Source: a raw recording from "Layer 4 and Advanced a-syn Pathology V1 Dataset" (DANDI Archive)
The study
Alpha-synuclein preformed fibrils, which seed Lewy-like aggregates, were injected into mouse primary visual cortex (V1), and neuronal calcium was imaged there in vivo months later. Thy1-jRGECO1a mice cover the advanced stage.

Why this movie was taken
It is one of many recordings collected to follow V1 activity, not picked for its content, and may be uneventful. Live mouse 1160, 12 months after injection; whether it received fibrils or was a control is not stated. Two-photon imaging of jRGECO1a, a red calcium indicator in excitatory neurons that brightens when they fire; it does not label aggregates. Left: fluorescence, fixed contrast. Right: same field, rise above each pixel's 30th percentile in this clip (dF/F), black 0% to white +34%; fine speckle is noise, embossed edges are tissue motion. The run is labelled DG, read as drifting gratings; stimulus times are not stored. The clip is raw frames 133-732 of 1500 at 10 Hz, four averaged per frame (0.4 s apart, 0-59.6 s), rigidly aligned and smoothed in time and space, so brief events are blurred. Bleaching is uncorrected. Scale unknown; the view may be rotated or mirrored.

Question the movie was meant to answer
Which parts of this V1 field, if any, change in calcium signal during the run, when, and are the changes separate or shared?

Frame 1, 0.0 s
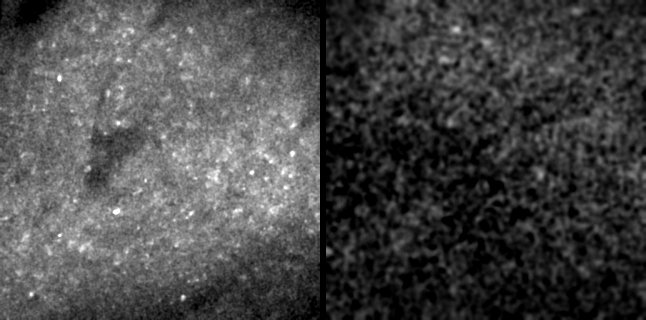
The tissue is primary visual cortex, where excitatory neurons carry jRGECO1a and report firing as calcium enters through voltage-gated channels, binds the sensor and raises its fluorescence for a fraction of a second or longer. Most of the signal here is a grainy mat with few clear cell bodies, so it is probably dominated by neuropil, the interwoven dendrites and axons. The dark branched gap is probably a blood vessel or its shadow, since vessels carry no indicator. The small bright puncta could be processes, but jRGECO1a is known to collect in lysosomes, and ageing neurons store autofluorescent lipofuscin; they are not evidence of alpha-synuclein aggregates, and brightness alone does not mean activity.

In mouse V1, drifting gratings normally drive neurons according to orientation and direction, while arousal and locomotion raise activity across many cells together. The run can therefore separate private, cell-sized events from a shared rise in neuropil.

At the start the network looks largely quiet. A weak, diffuse elevation covers the upper part of the field, with a few compact brighter spots that may be small active structures. Neither can yet be told from noise, slight tissue displacement or early bleaching; persistence and decay will decide.

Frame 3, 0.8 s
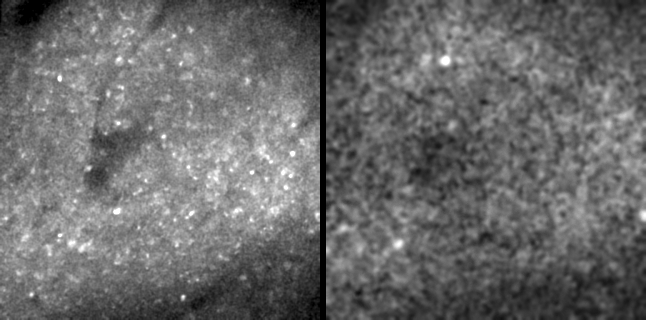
The local network moves from quiet to a shared calcium rise within 0.8 s. jRGECO1a signal climbs in two steps across the whole field, by about 6-7% in the upper part and 9-10% in the lower part, so many dendrites and axons in the neuropil are probably taking up calcium together. The vessel-like gap rises less in absolute terms, as expected where there is little indicator. A common drive, such as a visual response or a change in arousal, is probable, but neither was recorded here. The dF/F shows no strong embossed edges, so sideways movement is an unlikely source.

On top of this, a few compact structures rise further. One in the upper field and one in the lower left strengthen over successive frames, and another is bright at the right edge, so these are probably active somata or dendrites cut in cross-section. A spot just above the gap is already visible at 0.4 s and does not grow with them, so timing is not identical. Bleaching, considered earlier, cannot produce this increase.

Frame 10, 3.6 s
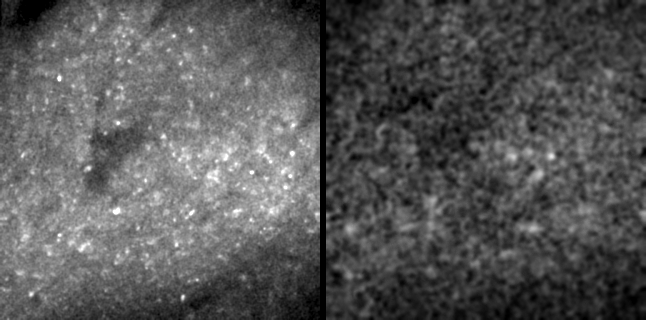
The shared calcium rise crests at about 1.2-1.6 s and then drains away, so the neuropil was probably carrying a transient burst of population input. The whole field takes part, and the lower field gains most (about 15% since the start, against 8-11% above). The elevation has weakened by 2.4 s and is mostly gone by 3.6 s. In Thy1-jRGECO1a mice the sensor loses half its signal within 0.11-0.18 s of the last response peak (PMC6181368), so a two-second decline probably reports mainly tapering input and firing rather than slow unbinding.

Compact structures keep their own timing within that shared event. The upper one stays bright through 2.8 s and fades by 3.6 s, whereas the lower-left one is lost between 1.6 and 2.4 s. Another near the right margin appears at 0.8-1.2 s, peaks around 1.6-2.0 s and is gone by 2.8 s. These staggered time courses favour separate active somata or dendrites over simple brightening of the neuropil.

By 3.6 s a small cluster right of the vessel-like gap rises while its surroundings fall. It could be local activity, but curved edges appearing from 3.2 s suggest slight tissue displacement, which may also exaggerate the late darkening.

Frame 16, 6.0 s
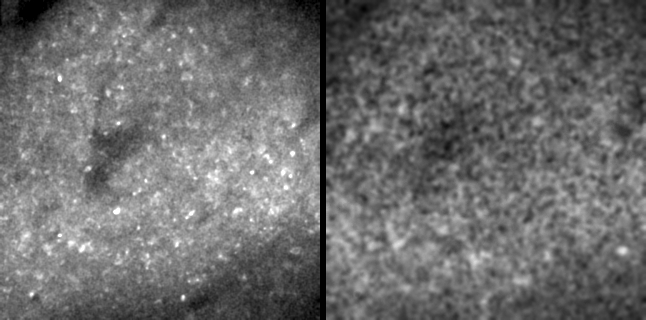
The network falls to a lull at about 4.0-4.4 s, close to its level at the start, then begins a second, slower shared calcium rise that is still under way at 6.0 s. jRGECO1a signal builds over four successive frames and again most strongly in the lower field (about 8-10%, against 5% above), the same bias as the first burst. The same portions of the neuropil are therefore probably being recruited again, although slow axial drift could mimic a regional rise: some puncta dim and a dark spot opens near the right margin.

Two compact structures in the lower right brighten together at 4.8 s, before most of this rise, and are gone by 5.6-6.0 s as the neuropil keeps climbing. These are probably private events in small neurites or somata, sharing an input or belonging to one cell. A third, farther right, appears at 6.0 s. The cluster beside the vessel-like gap persists to 4.0 s without clear edges, then fades, which favours brief local activity over displacement.

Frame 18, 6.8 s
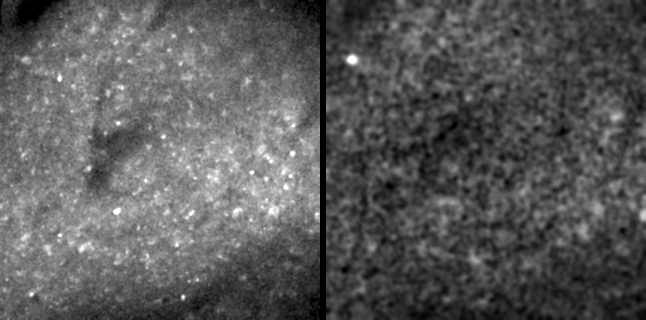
The second shared calcium rise ends almost as soon as it peaks. Neuropil jRGECO1a falls at both steps after 6.0 s, most clearly in the lower field, where the rise had been strongest, so 6.0 s was at or near its crest rather than midway through the climb. This fall is quicker than the two-second drain of the first burst. Population drive probably stopped abruptly, but the dark spot near the right margin closes by 6.4 s, so tissue settling back into focus may contribute.

Against this decline, one compact structure in the upper left switches on, visible at 6.4 s and intense by 6.8 s, when the raw fluorescence also shows it. Its growth while the neuropil falls makes it the clearest private event so far, probably a burst of spikes in a small soma or a dendrite crossing the plane. Weaker spots strengthen along the right side, one at the margin, while the 6.0 s spot at the lower right fades. Activity is therefore shifting from shared to local.

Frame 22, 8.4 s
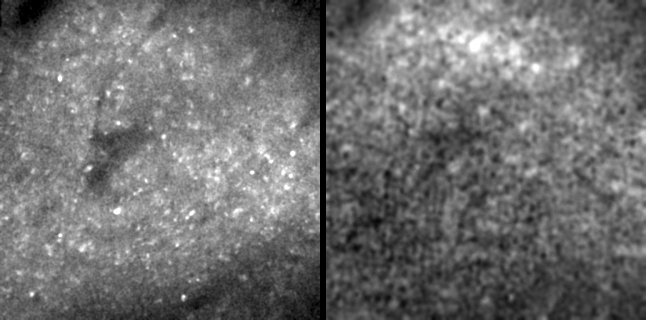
The network goes quiet by 7.2-7.6 s, then starts a third shared calcium rise, so the shift to local activity was only a brief interlude. From 8.0 s, jRGECO1a signal builds in the neuropil as a broad band across the upper field. By 8.4 s the upper field has gained about 12%, the middle 7% and the lower field only about 5%. The first two rises favoured the lower field, so this input, from a grating or a change in arousal, probably reaches the tissue with a different spatial pattern. Compact peaks within the band at 8.4 s may be active somata or dendrites, but their timing is not separate from the neuropil. Faint striping suggests a small sideways tissue movement, which could add local detail but not a rise this broad.

The upper-left structure stays intense at 7.2 s, fades at 7.6 s and is gone by 8.0 s. This smooth decay fits the end of a short spike burst followed by calcium clearance, and it does not rejoin the shared rise, which supports a private event.

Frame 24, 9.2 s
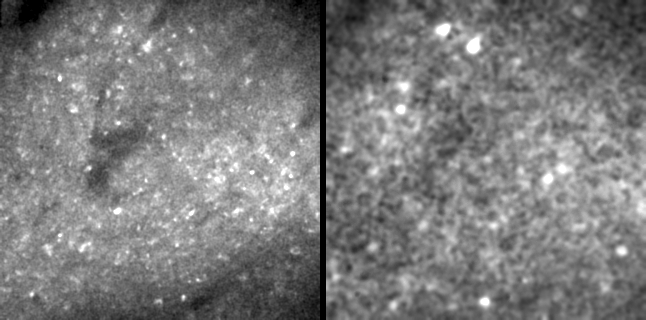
The network breaks into a scattered ensemble of strongly active structures as the neuropil rise redistributes. The upper band fades from 8.4 to 9.2 s while jRGECO1a climbs in the lower field and left, leaving a more even, moderate elevation, so population drive has probably spread through the tissue rather than stopped.

The strongest peak in the upper band intensifies as its surroundings fall, so it is a separate active structure, which could not be told at 8.4 s; a weaker peak to its right fades with the band. By 8.8 s a neighbour joins it, along with single structures at left, right of centre, lower right and the bottom. By 9.2 s the left and right-of-centre ones each gain a close partner. Several also brighten in raw fluorescence, and they lack paired dark edges, which favours spiking in small somata or dendrites over sideways displacement. Their near-synchrony suggests a shared input, perhaps a grating, reaching a selective subset, but close partners may belong to one cell.

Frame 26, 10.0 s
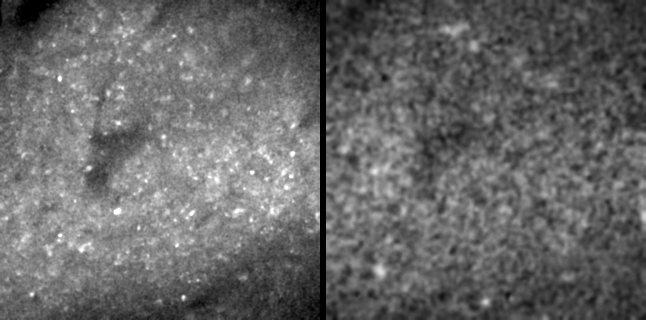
The coactive ensemble shuts down within 0.8 s, and the shared neuropil rise drains with it, so the common drive behind both has probably ended. The cells do not fade in step. By 9.6 s the right-of-centre pair and the lower-right structure have almost lost their jRGECO1a signal, whereas the upper pair, the lower of the left pair and the bottom structure stay bright, and only weak traces of the upper pair and the bottom one remain at 10.0 s. Those that outlast the others probably fired more or later spikes. Within the right-of-centre pair, the brighter member at 9.2 s falls below its later partner, which weakens the single-cell explanation.

Neuropil signal falls most in the upper field and at right, leaving a faint elevation at left. Many steady puncta hold their brightness in raw fluorescence, which argues against a broad loss of focus. One lower-left spot appears as the ensemble fades, possibly a new private event.

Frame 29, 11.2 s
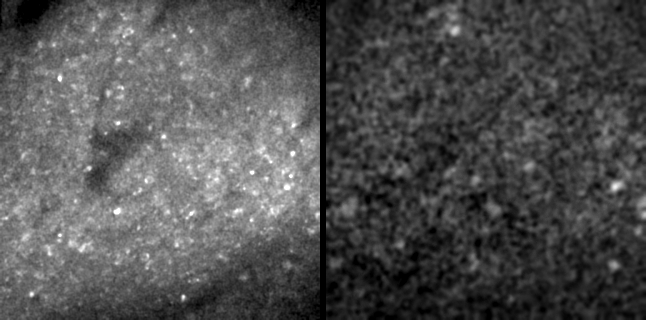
The network keeps draining toward rest, while a few structures fire out of step with it. Neuropil jRGECO1a falls at each step and is lowest in the lower left by 11.2 s, so the shared drive has probably not returned.

Against this decline, a structure in the upper field rises abruptly at 10.4 s, stays intense at 10.8 s and is dim by 11.2 s. It lies between the two members of the fading upper pair and matches neither: it was dim at 9.2 s, when both of them were near their peaks, and climbs as they fade. It is therefore probably a third, neighbouring cell firing in succession. A small ring in raw fluorescence there suggests a soma with a dim nucleus, though clustered puncta could look the same. The same place was bright at 0.0 s, so this is a repeat.

A left structure is active at 10.4-10.8 s and then fades, whereas two toward the right margin appear by 10.8 s and persist. This staggering favours separate events over a second coactive ensemble. The lower-left spot from 10.0 s is nearly gone by 10.4 s, so it was brief or noise.

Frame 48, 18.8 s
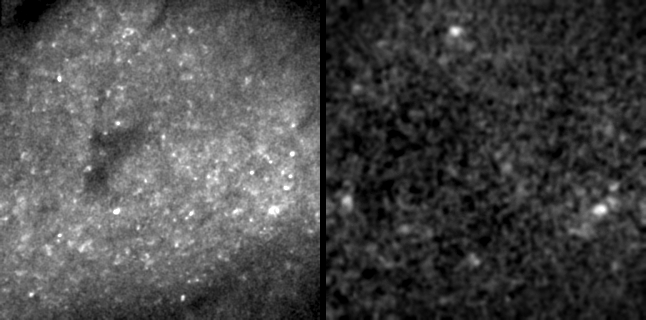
The network goes through two further shared calcium rises with local firing throughout. By 12.4 s neuropil jRGECO1a is up across most of the field. By 13.6 s the left has gained a little more while the right has fallen, and the tissue stays moderately raised through 15.2 s before reaching a lull at 16.4-16.8 s. A smaller rise covers the whole field at 17.6-18.4 s and is already ebbing at 18.8 s. This sequence probably reflects shifting common input.

Private events continue across both. Two separate upper-left structures are intense at 13.6 and 15.2 s, both also bright in raw fluorescence; the later one is the structure that fired alone at 6.4-7.2 s. Near the right margin, two or more neighbouring sites take turns between 15.2 and 17.6 s. At the left margin, one spot is active at 16.4 s and a close neighbour at 18.8 s. A lower site is weak at 15.2 s and stronger at 12.4 and 17.6 s, and the upper structure last strong at 10.8 s is intense again at 18.4-18.8 s. Recurrence at fixed places favours repeated spiking over noise. A lower-right structure is newly bright at 18.4-18.8 s.

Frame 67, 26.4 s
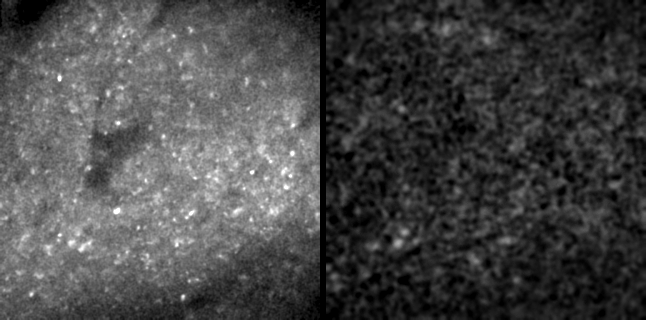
The network alternates between near-silence and weaker shared calcium rises, while small groups of structures take turns firing. By 20.0 s the neuropil is near its quietest, most clearly in the lower field, and the sites active at 18.8 s are dim. Yet three neighbours right of centre fire in succession between 19.2 and 21.6 s, so local spiking does not require a shared rise.

Neuropil jRGECO1a is modestly up across the field at 22.0-22.4 s, when the upper structure from 18.8 s fires again beside a partner below it. The upper field then darkens, while the lower field is clearly raised at 24.8-25.6 s and near rest at 26.4 s. These crests follow the one at 18.4 s by about 4 and 7.5 s, a spacing that suggests a repeated input.

During the last rise a structure just above the vessel-like gap and another at the upper edge are intense at 24.4-25.2 s. A smaller spot beside a steady punctum brightens at 24.8-25.2 s while the punctum itself hardly changes, so local activity is likelier than movement. A lower-left structure outlasts them, active at 25.2 and 26.4 s and bright in raw fluorescence, which favours real spiking.

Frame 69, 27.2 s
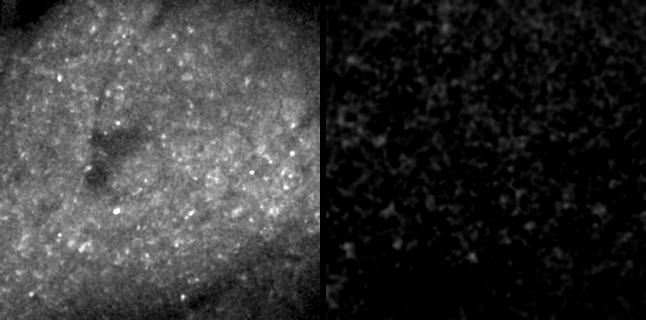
The network drops from near rest into one of its deepest lulls so far. Neuropil jRGECO1a falls at both steps, by about 5% in 0.8 s, and by 27.2 s most of the tissue, especially the lower field and the right, sits at or below its reference level, leaving only a faint patchy elevation in the upper and left parts. Shared input has probably lapsed. Raw puncta keep their sharpness and place, so the fall is not obviously caused by tissue movement.

The lower-left structure, active since about 25 s, loses most of its signal by 26.8 s and is only a trace at 27.2 s. The raw fluorescence dims there too, while nearby steady puncta hold, which fits calcium clearance after spiking stops. The upper-left structure that fired at 6.4-7.2 and 15.2 s rises again at 26.4-27.2 s, peaking at 26.8 s at about half its earlier strength. Its return to the same place favours a small real burst over noise. Otherwise the pause in local firing matches that in the shared signal.

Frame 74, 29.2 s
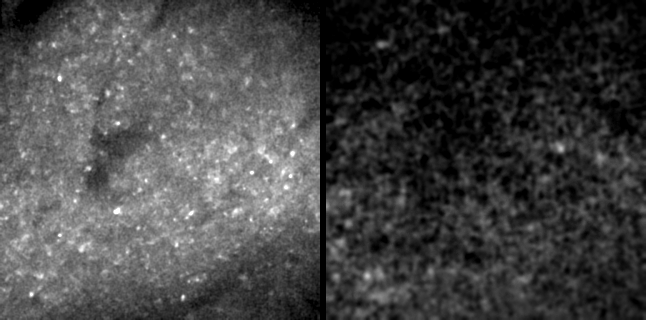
The network leaves its lull through a small coactive group, with the shared rise building behind it. The tissue is quietest at 27.2-27.6 s. By 28.0 s, jRGECO1a has jumped in a lower-left structure, a dimmer one to its right and the compact one just above the vessel-like gap that also fired at 24.4-25.2 s. The lower-left and upper ones also brighten in raw fluorescence. Their joint onset across the field suggests shared input to a few cells, probably each firing a short spike burst.

They then diverge: a close partner of the lower-left structure joins by 28.4 s and nearly matches it in relative rise at 28.8 s, while the other two fade. By 29.2 s only weaker signals remain from the lower-left pair, so the pair could be two neurons or two parts of one cell.

Neuropil signal climbs by about 7-9% in the lower field between 27.6 and 29.2 s and by only about 2% in the upper field. The group's decay while this rise continues shows that local and shared calcium signals are separable.

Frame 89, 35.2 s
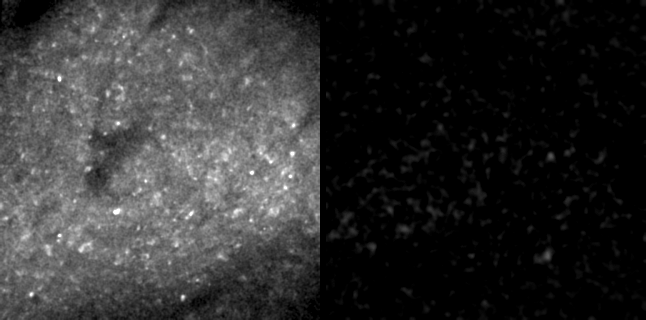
The network swings twice between shared calcium rises and deep lulls, while selected structures keep firing at their own times. The rise under way at 29.2 s reaches nearly the whole neuropil by 30.0-30.4 s, including the upper field, then collapses within 0.8 s. A weaker rise crests at about 34.0 s and gives way to near-silence at 35.2 s. The crests near 22, 26, 30 and 34 s are thus about 4 s apart, which suggests a repeating drive, probably the visual stimulus cycle. In both lulls the steady puncta keep their contrast, so overall brightness is unlikely to have dropped.

A left-margin structure, intense at 30.4 s with a faint streak beside it that could be a neurite, survives the collapse dimly at 31.2 s. The upper structure seen at 10.8, 18.8 and 22.4 s fires at the same time. By 32.0 s a scattered group fires against quiet neuropil. One lower-right member becomes intense by 32.4-33.2 s, also in raw fluorescence, then fades by 34.0 s and leaves a trace by 35.2 s, fitting a spike burst followed by calcium clearance. A nearby member is brief, strongest at 32.0 s, favouring separate timing.

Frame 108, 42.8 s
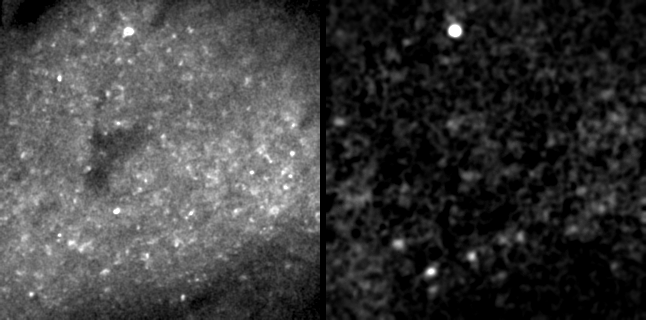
The network stays mostly quiet, with weak shared rises, while firing passes among small groups and ends in one of the run's strongest local events. Neuropil jRGECO1a rises faintly at lower right by 36.4 s and more broadly by 37.6 s, is near silent at 39.2 s, then repeats a modest rise at 40.0-40.4 s and a lull at 41.6 s before climbing again, most clearly at right and lower left.

The upper-left structure that fired at 6.8 and 15.2 s is strong again at 38.8-39.2 s, against near silence. At 40.4 s three left-side structures in a rough line fire together, also bright in raw fluorescence, and are lost by 41.6 s; they could be separate cells sharing input or parts of one neurite. Two lower sites already active in the 41.6 s lull persist to 42.8 s within a larger lower group.

From 42.0 s the recurrent upper structure, last bright at 30.4-31.2 s, becomes intense in both panels and rises about twice as far as it did at 10.8 s. Having no paired dark edge, it probably reports a stronger spike burst in the same cell, while the weaker firing elsewhere continues.

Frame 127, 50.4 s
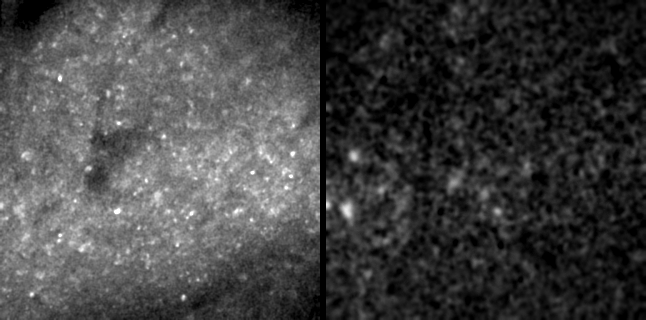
The network falls into its deepest lull and then recovers. Between 46.4 and 48.0 s the neuropil signal drops by about 11%, so every part of the field lies below its reference level and appears blank, then it climbs again to 50.4 s. Steady puncta keep their contrast within about 1% and stay sharp, which argues against a drop in excitation, detection or blood transmission, since that would dim them as well. A lapse in shared input to the neuropil is therefore the likeliest cause, and the slow dimming through the run helps to make late lulls look emptier.

Compact structures still report local firing. The strong upper event and most of the lower group have nearly gone by 44.0 s, when the structure just above the vessel-like gap, active before at 28.0 s, and two toward the right are active instead. A left structure is intense at 46.4 s, back near its resting contrast at 48.0 s, intense again at 49.2-49.6 s and weaker at 50.4 s. A ring-like raw outline suggests a soma, bursting twice. As it fades, an elongated structure below it, at the left-margin site active at 30.4 s, switches on amid a weak, field-wide recovery.

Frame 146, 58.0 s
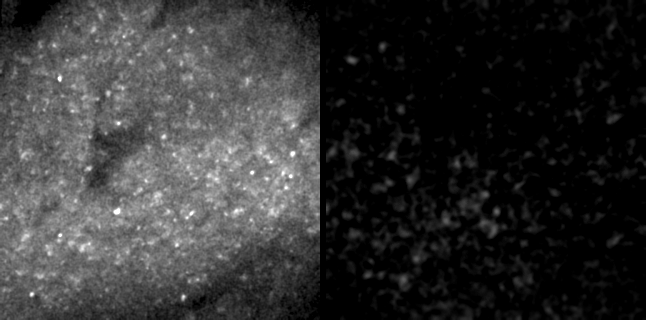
The network spends most of this interval at or below its reference level, broken by one brief coactive group and a weak shared rise near 54.0 s. The left structures active at 50.4 s are lost by 51.6 s as neuropil jRGECO1a falls. By 52.8 s a close pair above the vessel-like gap, a structure right of centre in the lower field and a weaker lower-left one are active against dark neuropil. The pair and the right-of-centre structure also brighten in raw fluorescence, so these are probably spike bursts in a few cells sharing input. Within the pair, the member active at 28.0 and 44.0 s leads from 52.4 s and is gone by 53.6 s, while its neighbour peaks later and lasts to about 54.0 s, which favours two cells. All have lost most of their signal by 54.4 s.

A near-blank field at 55.6 s repeats the 48.0 s lull while raw puncta stay visible. Bleaching may lower the late signal throughout, but cannot explain recoveries. By 58.0 s a faint, patchy rise occupies the lower and left field. Coming about 4 s after the rise near 54.0 s, it probably reflects renewed shared input.

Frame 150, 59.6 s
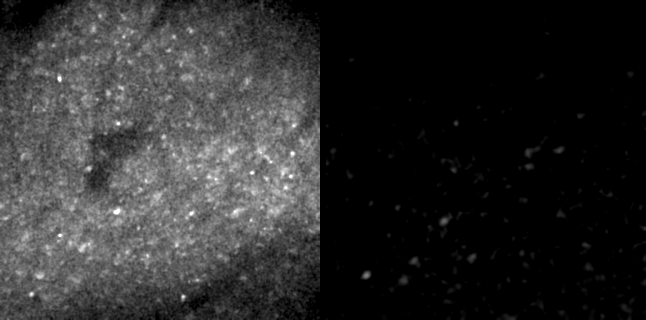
The network ends the clip with brief local firing against a fading background. The faint patchy neuropil rise of 58.0 s is mostly lost from the lower field by 58.8 s, while a weak elevation along the upper field at 58.4 s fades soon after.

One upper-left structure, only faint at 58.0 s, becomes intense at 58.4 and 58.8 s, also in raw fluorescence, then weakens at 59.2 s and leaves a trace at 59.6 s. It is the same structure that fired at 6.4-7.2, 15.2 and 38.8-39.2 s, so this cell has probably burst repeatedly. A right-margin structure rises with it but is gone by 59.2 s, and two weaker upper ones peak at 58.8 s, so any shared input recruited few cells. A lower-left structure appears at 59.2 s and persists as the upper field goes blank.

Across the clip, compact structures give the best evidence of separate firing, while the neuropil swings together on a cycle of about 4 s. The compact sites also tend to repeat at multiples of 4 s, each with its own timing within that cycle. This probably reflects the repeating visual stimulus, reaching the field as a shared input that different cells follow at different moments.

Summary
Excitatory neurons in this V1 field report firing through jRGECO1a: spikes admit calcium, the sensor brightens, and the signal fades as calcium is cleared. Two kinds of change overlap.

The diffuse signal, probably mostly neuropil, swings together about every 4 s. It crests near 1.4, 6.0, 8.8 and 12.4 s, then near 18, 22, 26, 30, 34 and 38 s, at 42-44 s, and near 46, 50, 54 and 58 s, with lulls between. The largest swings are about 10-15%. Different parts of the field can lead: the lower field gains most at 0-1.6 and 4.4-6.0 s, the upper field at 8.4 s. The near-blank lulls at 48.0 and 55.6 s continue this pattern. Steady puncta keep their contrast through the swings and sideways movement stays very small, so overall brightness and sideways displacement are poor explanations, though a small focal shift cannot be excluded. The whole field also dims by about 16% over the minute, from bleaching, waning input or both.

Compact structures, probably small somata or dendrites, fire briefly on their own schedules. One upper-left structure bursts at 6.4-7.2, 15.2, 38.8-39.2 and 58.4-58.8 s, and weakly at 26.8 s. Scattered groups fire at 8.8-9.2, 28.0, 32.0, 40.4 and 52.8 s. By 59.6 s only weak local signals remain, including one at lower left.

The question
The changes are both shared and separate. The neuropil rises and falls across the whole field, for example the rise at 0.8-1.6 s and the low state at 35.2 s. Separate changes are clear too: the upper-left structure at 6.8 s stands alone as the neuropil falls, and upper, left-margin and lower-right structures are bright at 18.8 s against quieter neuropil. Several also brighten in raw fluorescence, without paired dark edges. Small groups sometimes start together, as at 8.8-9.2 and 28.0 s, then fade at different rates. The 4 s cycle links the two kinds: a single site tends to fire again after a multiple of 4 s, but different sites fire at different moments in the cycle. The same period appears in another run of this mouse and in runs of two other mice, though not in this mouse a month later. A repeating stimulus schedule is therefore probable. Stimulus times were not stored, so no event can be assigned to a particular grating, and nothing here indicates treatment or pathology.

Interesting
1. Some sites fire repeatedly. The upper structure is bright at 0.0 s and fires at 10.4-10.8, 18.4-18.8, 22.4, 30.4-31.2 and, most strongly, 42.0-43.6 s, mostly about 4, 8 or 12 s apart. This could be a tuned neuron revisited by its preferred stimulus. I am confident of recurrence and fairly confident of the 4 s cycle, less of its cause. Aligning events to logged grating directions and to blank-screen periods would test it.

2. Close neighbours switch on together or in succession but follow different time courses, as in the right-of-centre pair (9.2-9.6 s), the lower-left pair (28.0-29.2 s) and the pair above the vessel-like gap (52.4-54.0 s). They could be two neurons sharing input, or compartments of one cell. My confidence is low. Faster, higher-magnification imaging with a z-stack or sparse labelling would separate these.

3. Many bright puncta hold steady while the neuropil around them swings, some at the same places at 0.0 and 59.6 s. They could be indicator in lysosomes, where jRGECO1a is known to collect in Thy1 lines (PMC6181368), or lipofuscin. I am fairly confident that they are not firing, but their identity is a guess. Spectral imaging, unlabelled littermates and lysosomal staining would test it.

